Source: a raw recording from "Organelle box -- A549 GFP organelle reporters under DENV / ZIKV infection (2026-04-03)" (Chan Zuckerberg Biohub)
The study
Live human A549 lung adenocarcinoma cells, each well carrying one GFP-tagged organelle marker, were imaged in 3D every 6 h on a spinning-disk confocal, either uninfected or infected with dengue or Zika virus. With this marker there are 9 dengue fields (well C6), 9 Zika fields (D6) and 17 uninfected fields (A6, B6).

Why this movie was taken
It is one of many fields collected to compare organelle reporters across these conditions; it was not chosen for what it shows and may be uneventful. This is a dengue field, well C6. Left: GFP-tagged MAP1LC3B, a marker for autophagosomes, as a maximum projection that may not span the cells' whole depth (gamma 0.7; brightest parts can saturate). Right: label-free phase, one plane. Scale 0.352 µm per pixel. Only 4 frames, at 0, 6, 12 and 18 h after the first; filming began a few hours after virus was added, dose not given. No channel reports which cells are infected. Cells can move, divide or detach unseen between frames. No correction for bleaching, drift or focus was added. Fields of one well may overlap and are not independent replicates.

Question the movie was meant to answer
Do the distribution and brightness of the MAP1LC3B signal, and the cells' appearance in phase, change over 18 h in a dengue-infected well, and if so, how?

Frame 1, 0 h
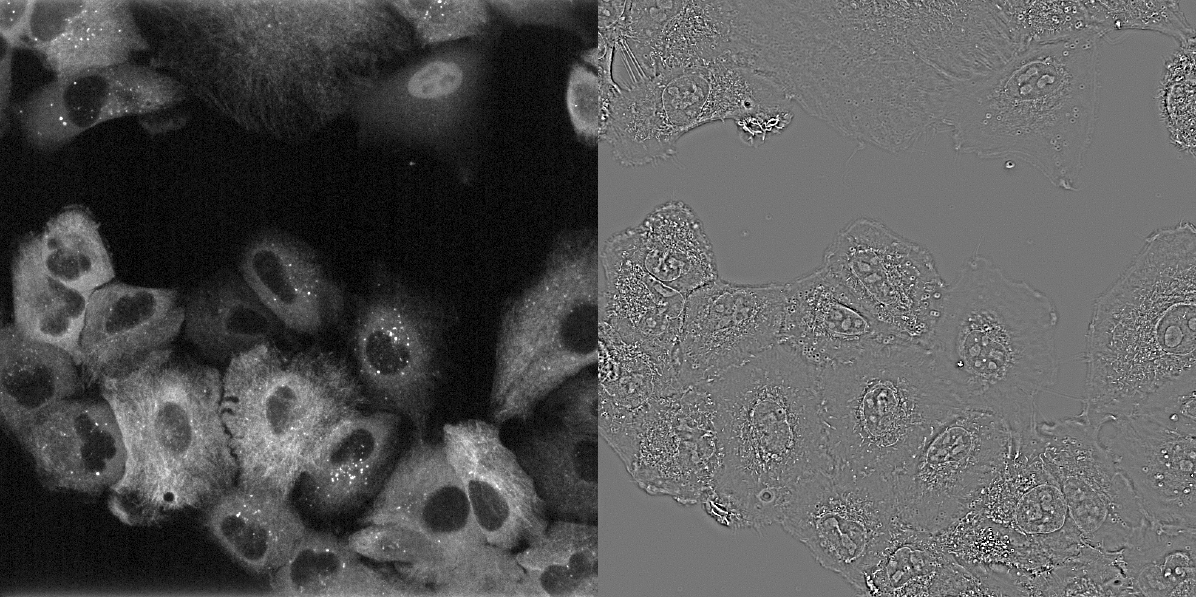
These A549 epithelial cells carry GFP-MAP1LC3B (LC3B), which reports one step of autophagy. In the soluble form, LC3B spreads through the cytosol; when autophagy machinery attaches it to phosphatidylethanolamine, it gathers on autophagosome membranes as puncta, which later fuse with lysosomes. Puncta therefore reflect formation minus clearance, not flux, and GFP dims in acidic lysosomes. Dengue replicates on remodelled ER, and in other cell lines it raises LC3 puncta and redirects autophagy toward lipid droplets. The experiment asks whether such a shift appears here.

At this first time point, a few hours after virus was added, most LC3B is still diffuse, with nuclei darker than cytoplasm. Several cells hold bright puncta, often clustered beside the nucleus, while neighbours have few, so autophagosome load already varies; basal turnover could explain this as well as early infection. The broad, bright cells show fine fibrous texture, probably LC3B along microtubules, a known association. In one cell of the upper group, LC3B is instead concentrated in the nucleus and excluded from nucleoli, consistent with a known nuclear, deacetylation-regulated pool. Reporter level also differs between cells. Phase shows mostly flat, spread cells with distinct nucleoli, in islands bordering open substrate, with no widespread rounding or detachment. Which cells are infected is unknown.

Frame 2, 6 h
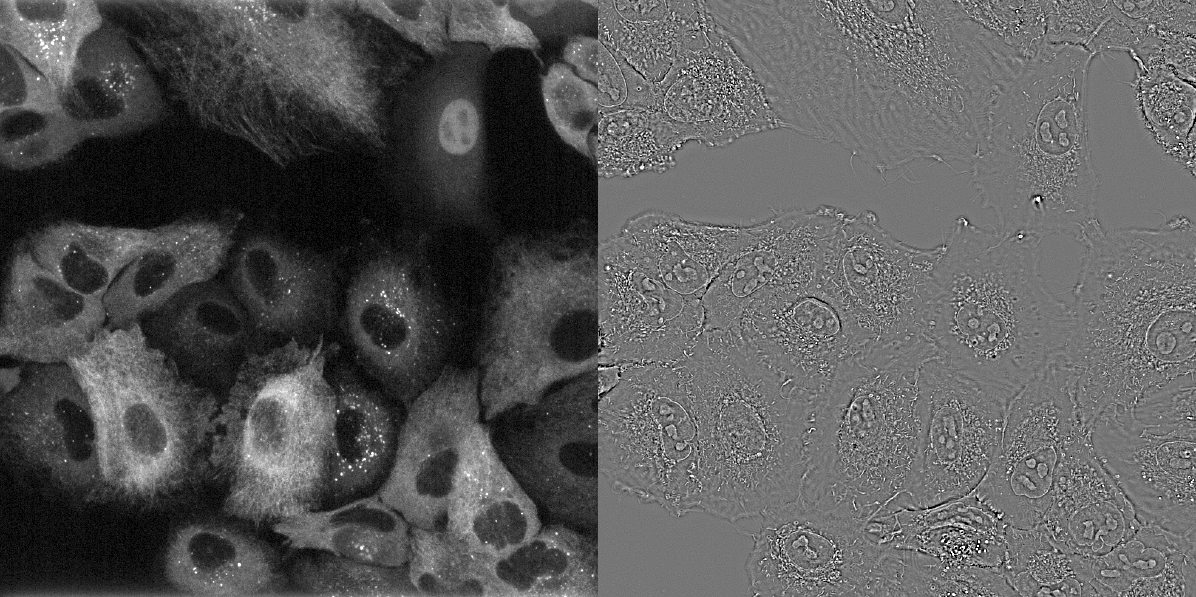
Autophagosome load rises in some cells while others stay mostly diffuse, so this is cell-by-cell divergence rather than a field-wide switch. The cell beside the right-hand fibrous cell shows it best: its LC3B puncta, clustered on one side of the nucleus at 0 h, are now more numerous and form a broad arc around it, while its diffuse signal looks dimmer. That fits cytosolic LC3B being lipidated onto membranes, though slower lysosomal clearance would also accumulate puncta, and a change in cell shape could alter the diffuse signal. A cell at the island's upper edge gains small puncta too, while its neighbour gains none obvious.

The two fibrous cells remain puncta-poor. They now meet through thin, ragged margins, and the right one has gathered LC3B around its nucleus, probably as its body narrowed and thickened. The nuclear LC3B cell keeps that pattern, suggesting a lasting state.

Phase shows cells moving and spreading with intact nucleoli and no widespread rounding. Dengue cannot be singled out as the cause.

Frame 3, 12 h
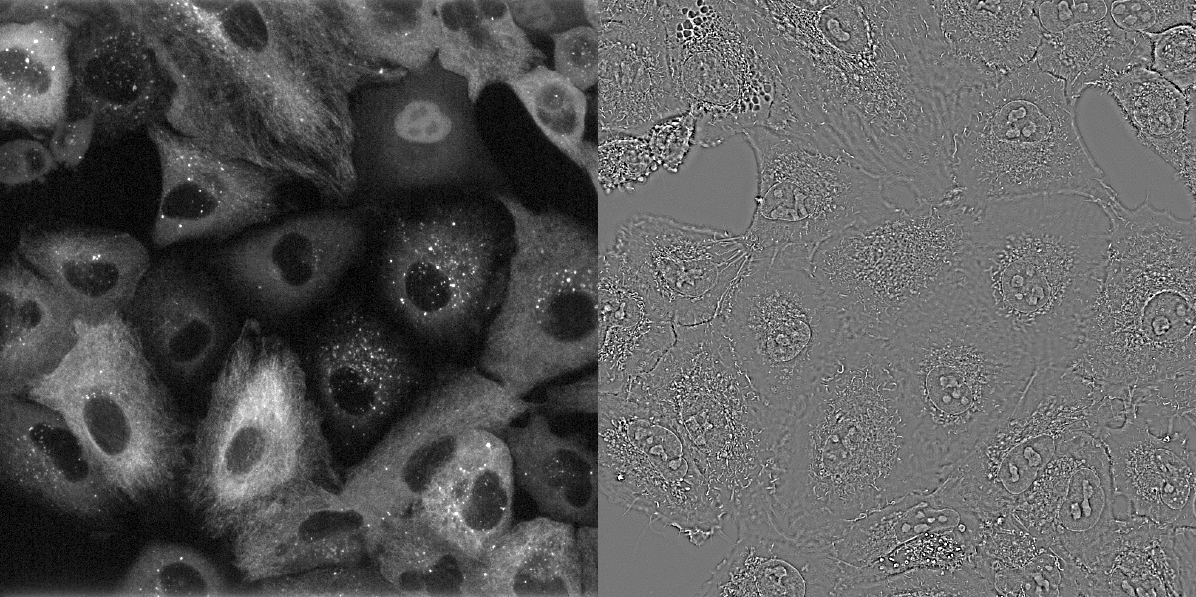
Autophagosome load diverges further between neighbours. The cell beside the right-hand fibrous cell now carries a dense field of small LC3B puncta on one side of its nucleus over very weak diffuse signal, and the puncta-bearing cell above it has gone from a perinuclear cluster to roughly twice as many, widely scattered puncta. The large cell at the right margin also gains puncta near its nucleus. Continued LC3B lipidation, or puncta forming faster than lysosomes clear them, would explain this; spreading could add to the dimmer diffuse pool. A cell on the island's upper edge that was already sparse now shows almost none. The edge cell that gained small puncta by 6 h has probably crawled into the gap still carrying them, since retraction fibres stretch between its likely new place and the island.

The two central fibrous cells stay puncta-poor. The nuclear LC3B cell keeps its pool about three times brighter than its cytoplasm and has no clear puncta, so little of its LC3B appears lipidated. Phase shows cells migrating into the gap between islands. One upper-left cell now holds sharply rimmed vacuoles, roughly 3 µm across, on two sides of its nucleus. Its diffuse LC3B is very weak, its puncta are scattered, and no LC3B ring outlines the vacuoles, so enlarged autophagosomes are unlikely; swollen endosomes, macropinosomes or dilated ER could produce them. Without an infection marker, none of this can be assigned to dengue.

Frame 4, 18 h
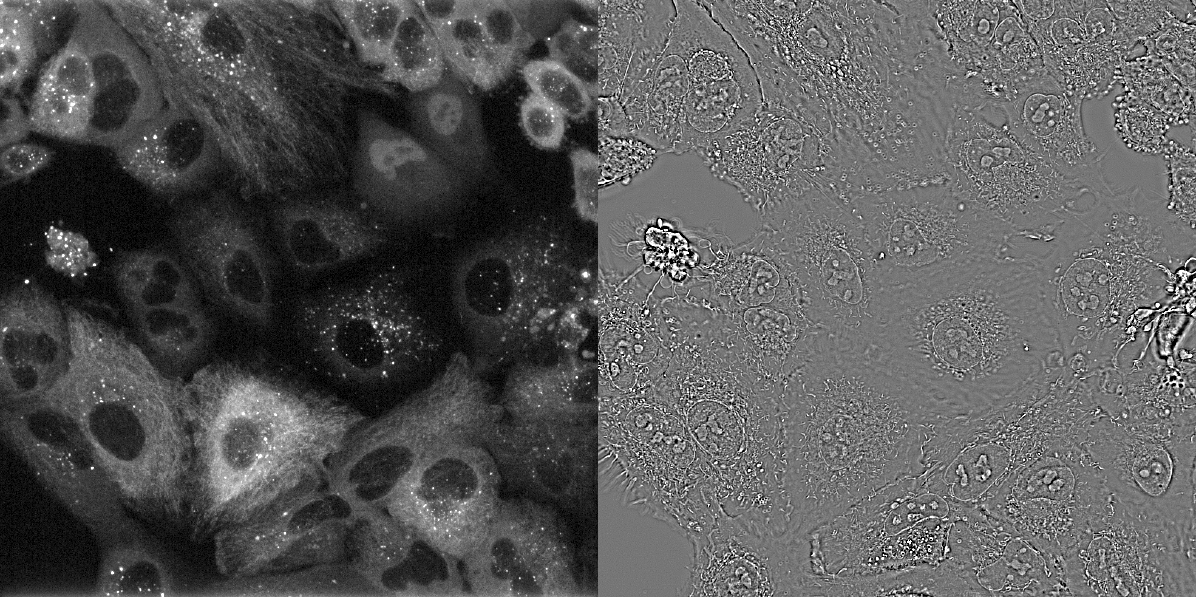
Autophagosome load now rises across much of the field, and the first clear cell collapse appears. Bright LC3B puncta per cell area reach about 1.6 times their 12 h density, leaving dying material out. The dim cell beside the right-hand fibrous cell, if followed correctly, carries more puncta than before, so formation still seems to outpace clearance there. All three large fibrous cells take part: the two central ones, puncta-poor until now, gain bright clusters beside their nuclei, and the upper one fills its perinuclear region with large puncta. They keep their fibrous LC3B, so that state does not prevent autophagosome accumulation.

Two adjacent, smaller cells carry nuclear LC3B where there had been one, probably daughters of an unseen division. Both remain free of clear puncta, and their nuclear signal is dimmer, about twice that of their cytoplasm.

At the left gap, a cell has shrunk into a blebbed body with retraction fibres and clumped LC3B, consistent with dying; it lies close to where a spread island-edge cell with perinuclear puncta stood at 12 h, and that cell is no longer found. Similar refractile, LC3B-clumped material occupies the right margin, where the large cell that had gained puncta stood, so that cell probably collapsed too. The upper-left vacuoles are no longer evident. Most cells remain spread with intact nucleoli, so damage is local. Four uninfected fields show no comparable rise in puncta from 0 to 18 h, which makes an effect of infection plausible but, with no marker of infected cells, unproven.

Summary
GFP-LC3B moves between a diffuse pool and autophagosome membranes, so puncta report formation minus lysosomal clearance, not flux. At 0 h most A549 cells held mainly diffuse LC3B, with perinuclear puncta in several. By 6 h puncta rose in some cells, clearest beside the right-hand fibrous cell, without a rise across the field. By 12 h two dim neighbours held many scattered puncta while other cells stayed low, and one upper-left cell was vacuolated. At 18 h the rise became widespread: bright puncta per cell area roughly doubled from the 0 h level, and all three large fibrous cells carried perinuclear clusters. Strongly punctate cells often had little diffuse signal, consistent with lipidation but also with flattening or lower expression. Migration makes some identities uncertain across 6 h gaps. Cells spread into the gap by 12 h, and one nuclear-LC3B cell had become two by 18 h. Two sites of collapse appeared at 18 h, probably where punctate cells had stood, but most cells stayed spread.

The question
Largely answered for this field; the cause is not. Distribution changes: bright puncta go from about 32 per 10,000 µm² of cell area at 0 and 6 h to 40 at 12 h and 63 at 18 h, unevenly between cells. Typical diffuse brightness falls by about 18% over 18 h, while mean signal over the whole field hardly changes. A second dengue field of the same well shows the same direction (puncta about 1.8-fold, diffuse signal down about 13%), although it is not an independent replicate. Four uninfected fields show no such rise (0.75 to 1.15-fold) and little diffuse change, though cell cover also grew there, so bleaching and spreading alone are unlikely explanations. One uninfected field held nearly as many puncta throughout as this one reached at 18 h, so the level alone is not diagnostic. Phase shows migration and gap filling, vacuoles in one cell at 12 h and local collapse at 18 h, without widespread cytopathic change. This fits dengue raising autophagosome numbers, as in other cell lines (PMC3185800), but a well difference remains possible, no marker identifies infected cells, and slower clearance and greater formation remain indistinguishable.

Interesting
First, LC3B stays concentrated in the nucleus and excluded from nucleoli in one cell through 12 h, about threefold over cytoplasm and without clear puncta, then in two smaller adjacent cells at 18 h. Soluble EGFP-LC3 is nuclear-enriched about 1.8-fold in COS-7 cells, even when it cannot be lipidated (PMC2843706), so a largely unlipidated pool could look like this; altered acetylation is another possibility. Inheritance is probable, since division was unseen. Frequent imaging, acetylation-site mutants and endogenous LC3 staining would test it.

Second, fibrous LC3B persists in a few cells and coexists with puncta, from 12 h in the large upper cell and in all three by 18 h. Fibrous cells also occur in uninfected fields, so infection is not needed. Microtubule binding is likely but unproven, and high reporter expression could promote it. Tubulin co-imaging, nocodazole and a lipidation-deficient LC3B (G120A) would separate binding from lipidation.

Third, rimmed vacuoles roughly 3 µm across fill parts of one dim, punctate cell at 12 h and are not evident there at 18 h. No LC3B ring outlines them. The second dengue field has heavily vacuolated cells at 18 h, and I saw none as marked in four uninfected fields; the numbers are too small to link them to infection. Swollen endosomes, macropinosomes or dilated ER are candidates. Dextran uptake, ER and lysosome markers and dengue-antigen staining would help.

